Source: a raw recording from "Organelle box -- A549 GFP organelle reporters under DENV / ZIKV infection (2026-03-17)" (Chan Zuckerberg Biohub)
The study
Live A549 human lung adenocarcinoma cells, each well carrying one GFP-tagged organelle marker, were imaged in 3D every 6 h on a spinning-disk confocal, as uninfected controls (two replicate wells) or with dengue or Zika virus. With this marker the record lists 17 uninfected fields (wells A4, B4) and 9 dengue fields (well C4).

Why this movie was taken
It is one uninfected control field, well B4, from a systematic collection made to compare organelle markers with and without infection; it was not chosen for any event. Left: GFP-tagged SLC3A2, a plasma membrane marker, as a maximum projection that may not span the cells' whole depth, reduced in size, gamma 0.7, fixed contrast, brightest parts possibly saturated. Right: label-free phase reconstructed from brightfield, one plane. There is no separate nuclear or infection marker. Scale 0.353 µm per pixel, about 210 µm across each panel. Five frames, at 0, 6, 12, 18 and 24 h after the first; cells can move, divide or detach unseen between them. No bleaching, drift or focus correction was added. Fields of one well may overlap and are not independent replicates.

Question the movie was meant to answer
Without virus, do the cells' number, shape and arrangement and the SLC3A2 signal change over 24 h, and if so how, as a baseline for the infected wells?

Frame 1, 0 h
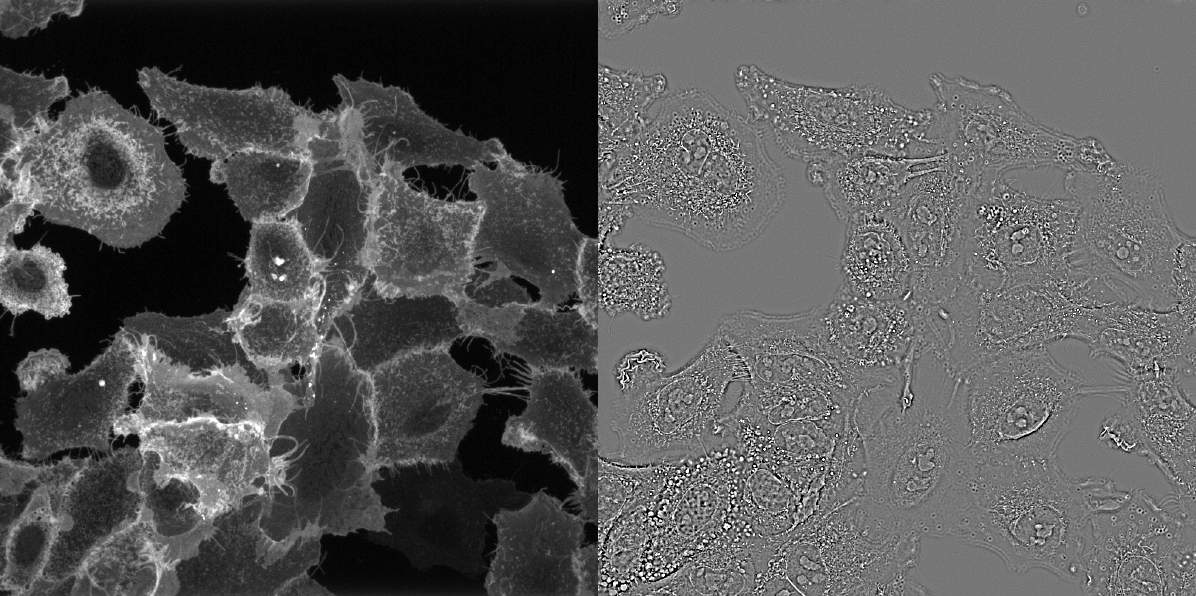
These A549 cells, from an alveolar type II-like adenocarcinoma line, form a loose epithelial sheet with open substrate still to fill. SLC3A2 (CD98 heavy chain) is a single-pass glycoprotein that brings amino acid transporters such as LAT1 to the plasma membrane and, in other work, supports β1-integrin signalling, linking nutrient uptake to adhesion and growth. The five time points ask how far uninfected cells divide, move and remodel this membrane in a day, the baseline for the virus wells.

At the start the sheet looks viable and adherent: the phase image shows flat cells with intact nuclei, clear nucleoli and many granules, perhaps lipid droplets or lamellar bodies. SLC3A2 outlines whole cells, including short microvillus-like projections, fine edge fibres and bright borders where membranes abut or overlap. One broadly spread cell carries dense projections around its nucleus and a smooth, thin lamella outside them; the dark centre probably means its dome rises above the imaged depth. A smaller, compact cell nearby is studded with projections, so it may be poorly spread or retracting. Brightness differs between neighbours, probably from unequal expression and membrane folding. A few intense spots could be endocytic compartments or shed membrane. No cell is clearly in mitosis.

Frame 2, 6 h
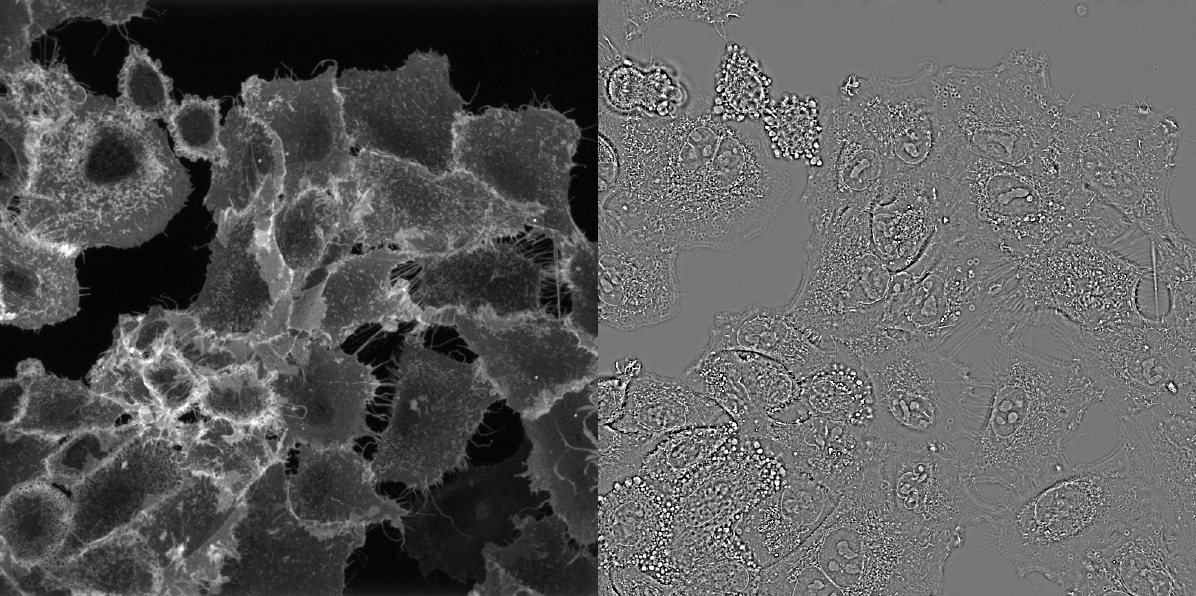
The sheet is remodelling by migration and spreading, and open substrate falls from about a third to a fifth of the field. The six-hour gap makes individual tracks uncertain. At the left edge, where the compact, studded cell sat, a broader cell with a smooth lamella now touches the large spread cell. If it is the same cell, it was poorly spread rather than dying. The large cell holds its place, and phase shows two abutting nuclei under its dark centre, so it is probably binucleate. Over its free edge the projections still stop about 20 µm from the centre, leaving a smooth rim; they reach farther only toward the new neighbour.

Beside it, two small, touching, rounded cells have appeared, ringed with SLC3A2-lined blebs. They are probably sisters just after division, when cortical contractility is still high and respreading has not begun; early apoptosis or detachment could look alike. A third refractile cell next to them is pinched into a dumbbell about 26 µm long, which could be cleavage or blebbing retraction.

On the right, fine membrane fibres bridge gaps where two neighbours that touched at 0 h have pulled apart. Others radiate from a thick, granular cell with no nuclear outline in focus, which is retracting, perhaps into mitosis. Cells at lower left are more crowded, with brighter borders probably from stacked membranes, not more SLC3A2. The earlier intense spots are mostly gone, so they were transient or moved.

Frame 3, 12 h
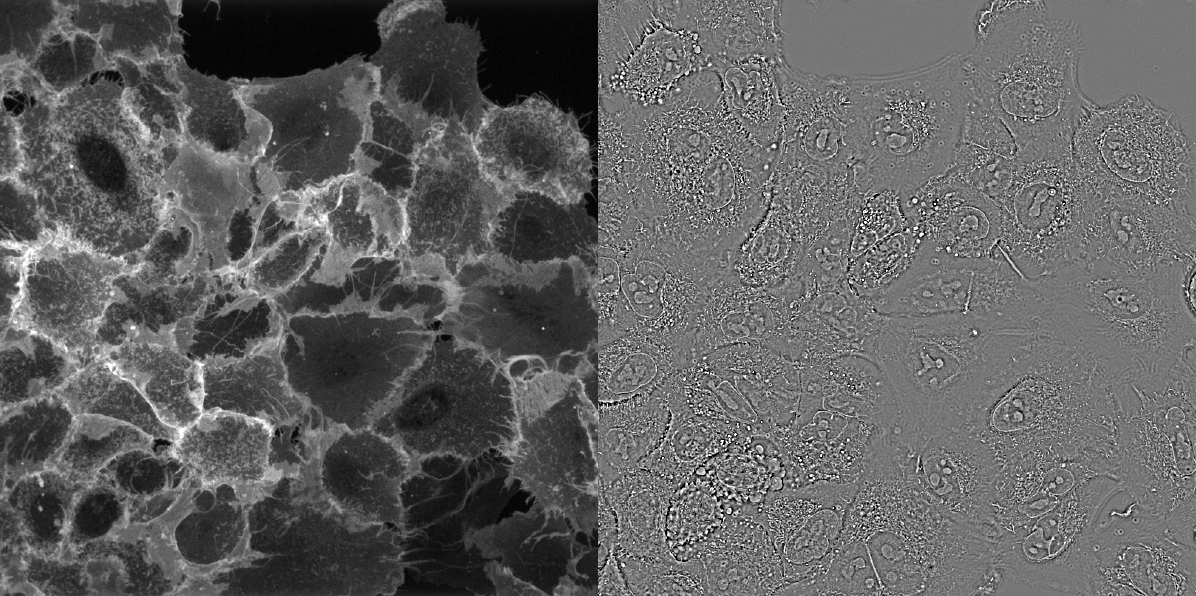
The sheet has closed more than half of its remaining open ground within six hours, so at 12 h about nine-tenths of the field is covered. The left-hand gap is filled with flat cells, through spreading and migration and perhaps division; more cells are in view, but some may have crawled in. Near the centre, two narrow cells, each with its own nucleus, are pressed along a straight border where one domed cell with a single nucleus stood at 6 h, so they are probably new sisters. Both blebbing cells are gone from their place, where flat cells with intact nuclei now lie and no debris remains. Near the former dumbbell cell's place, a cell still fringed with blebs has an intact nucleus and nucleoli. This favours post-mitotic respreading over apoptosis, though identity is unproven.

The large cell holds its position, but its free lamella has given way to contacts all round, and projections now reach nearly to its borders. Its dark centre has become an oval, with the two nuclei along that axis. Beside it, smooth sheets about twice as bright as flat neighbours are probably lamellae overlapping other cells, which adds membrane signal without more SLC3A2 if the layers lie within one optical section. The remaining upper gap has a smooth, concave edge, suggesting tension, perhaps from an actin cable, as concave edges in other epithelia close by a purse string (PMC12527913). Fine fibres still span the lower-right gap.

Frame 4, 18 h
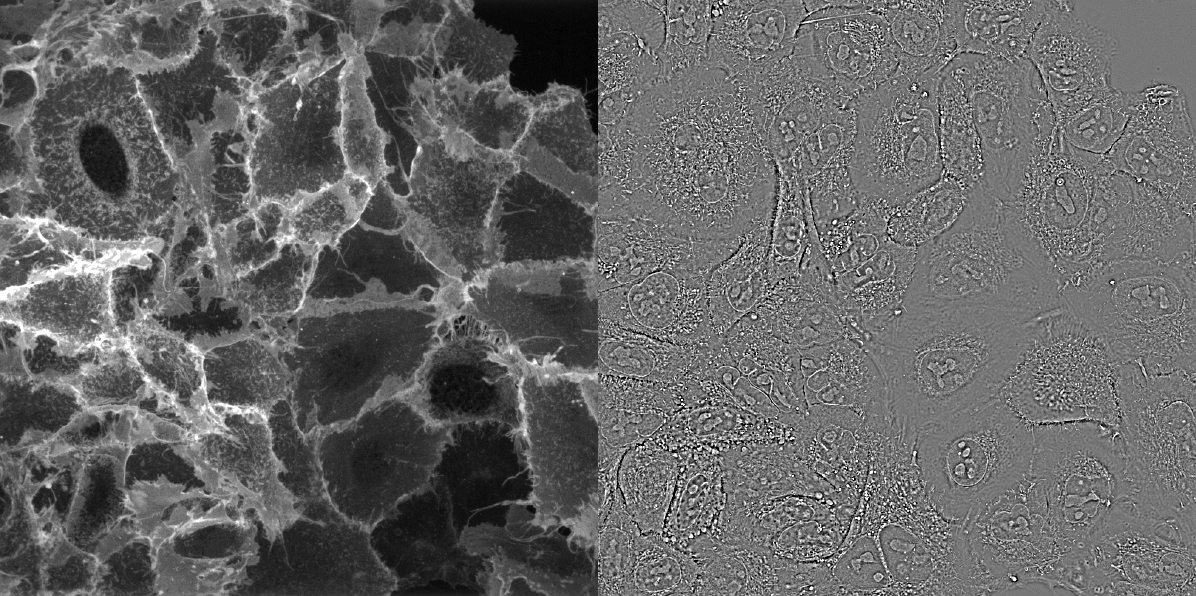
Cells have closed the concave upper gap, leaving open substrate only at the upper right apart from small slits, so about 95% of the field is covered. Phase shows flat cells with intact nuclei where the gap was, so migration and spreading, perhaps with unseen divisions, filled it; any edge tension did not prevent closure and may have helped it.

With little free space left, cells are reshaping against each other. The broad, smooth lamella beside the large cell has shrunk to ragged strips, a straight SLC3A2-rich border now bounds that cell, and narrow cells are wedged next to it. Contact probably limits lamellipodia, leaving shorter overlaps. Bright bands at the left edge are probably stacked or ruffled membrane.

The large cell keeps its place and dark oval, and its two nuclei still lie along the oval, each with a faint rim in phase, so the binucleate reading holds. A right-hand cell has drawn in and thickened, with a dark centre and fibres along its upper edge, suggesting retraction and a taller dome. Unlike its flat neighbours it shows no nuclear outline or nucleoli in focus, only coarse granules, which fits early mitotic rounding but also a cell body lifted out of the phase plane. No cell is clearly dying.

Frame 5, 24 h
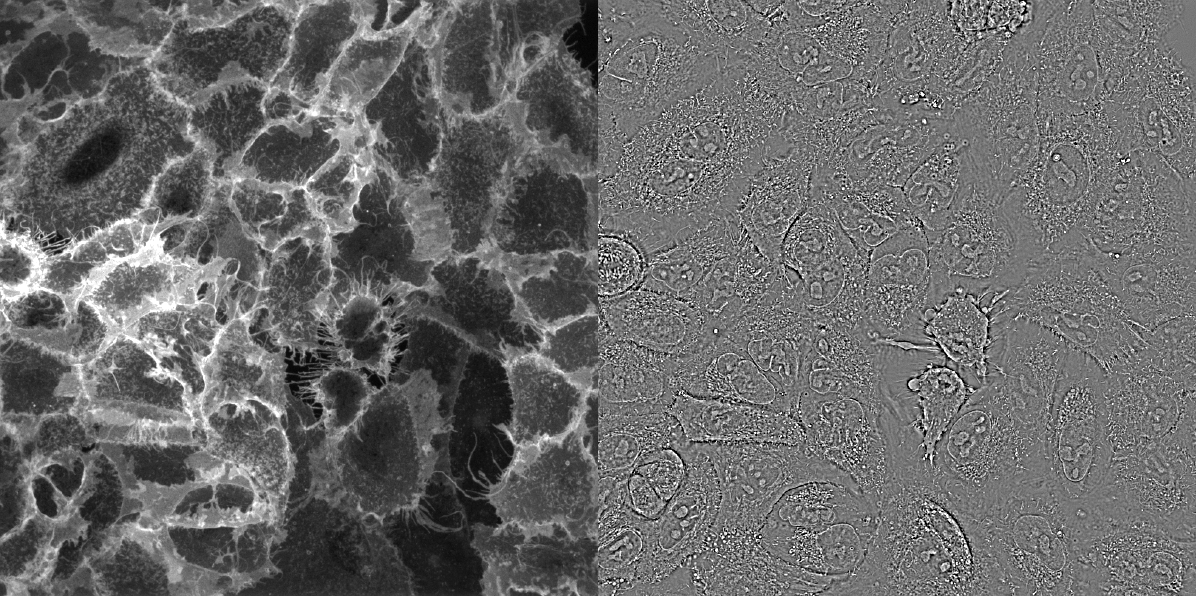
The sheet is now packed into smaller cells. About 57 nuclei and rounded cells are in view against about 31 at the start, close to a doubling, and covered area per nucleus has fallen by roughly a fifth. The upper-right opening has shrunk to a corner sliver, yet the sheet still opens locally as cells round up. Two small, compact cells near the centre have pulled in their margins, exposing substrate crossed by parallel SLC3A2-lined retraction fibres. They are probably sisters beginning to respread, though injury or detachment could look similar. The compact cell seen at 18 h is no longer in its place, about 40 µm away; it could be their mother, but the gap hides the link.

At the left edge, a spherical, sharply rimmed cell about 21 µm across, tethered by similar fibres, is the strongest candidate for mitosis. It has no nuclear outline, and rod-like bodies lie in two bands beside a clear midzone, possibly chromosomes separating in anaphase. A dense, granular cell at the top edge could be mitotic or dying.

The large cell's dark oval has rotated and narrowed while the cell stayed put, and its two nuclei have turned with it, supporting a binucleate cell. SLC3A2 remains at plasma membranes throughout, and its mean signal over covered area is now about a quarter above the start, probably because crowding adds edges and folds, though more protein is not excluded. This baseline includes crowding, probable division and strong remodelling without virus.

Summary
These A549 cells behave as a growing, motile epithelial sheet that fills free substrate and then packs. SLC3A2, the partner that brings amino acid transporters to the surface in other work (PMC10562705), marks the membrane being folded, stretched and pressed together. At 0 h the cells formed a loose sheet with wide gaps, free lamellae and projections. By 6 h they had shifted shape and neighbours; two small blebbing cells, possibly sisters, and a dumbbell-shaped cell had appeared beside a large, binucleate-looking cell. By 12 h flat cells filled the left-hand gap and the pair's place, favouring respreading over death, and a second sister-like pair lay near the centre. By 18 h the concave upper gap had closed and the broad lamella beside the large cell had shrunk to strips, probably because contact limits protrusion. At 24 h smaller cells filled nearly the whole field, yet a compact central pair had reopened local space, trailing retraction fibres, and a round cell at the left edge looked mitotic. Migration and spreading closed the gaps; division probably contributed much of the added number, but the 6 h intervals hide it.

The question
Largely answered for this field. Without virus, countable nuclei and rounded cells rise from about 31 to about 57, and open substrate falls from about 31% (0 h) through 21, 9 and 4% to about 1% (24 h), as a gapped sheet becomes nearly confluent and then packed. Cell shapes change from free-edged to neighbour-bounded. SLC3A2 stays at the plasma membrane in every frame, but its pattern moves from free edges and projections toward a network of bright borders. Its mean signal over covered area dips slightly at 6 h, then ends about 25% above the start. Three other control fields, from both wells, also fill in and end 23 to 57% higher, so brightening accompanies crowding. Stacked or folded membranes could explain this without more protein; partial depth prevents measuring amount. Two dengue fields examined fill in too, yet their covered-area signal ends within about 4% of the start; too few fields and unmatched density leave the cause open. Division versus immigration is unresolved. Infected wells need density-matched comparison.

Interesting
1. The large cell stays in place and shows two nuclei in phase from 6 to 24 h. Its projections stop about 20 µm from the centre over the free lamella at 0 and 6 h, then spread nearly to its borders by 12 h, as that lamella disappears. Contact may convert thin lamella into folded upper surface. The projection change is clear; two nuclei are likely. Test with a nuclear dye, full-depth stacks and actin imaging.

2. Compact cell pairs at 6 and 24 h keep SLC3A2 on blebs or retraction fibres. Such fibres could guide respreading after division, as in other cultured cells (PMC7614879). Division is moderately likely, injury possible; the banded round cell at 24 h and the near-doubling support active division. Test with a histone reporter, a caspase dye and imaging every 5 to 10 minutes.

3. Smooth sheets beside the large cell at 12 h, about twice as bright as flat neighbours, suggest lamellae sliding over or under them, then withdrawing by 18 h. This could reflect incomplete contact inhibition in carcinoma cells. I am moderately sure of overlap, less of its cause. Test with mixed-colour membrane labels, z-sections and E-cadherin perturbation.

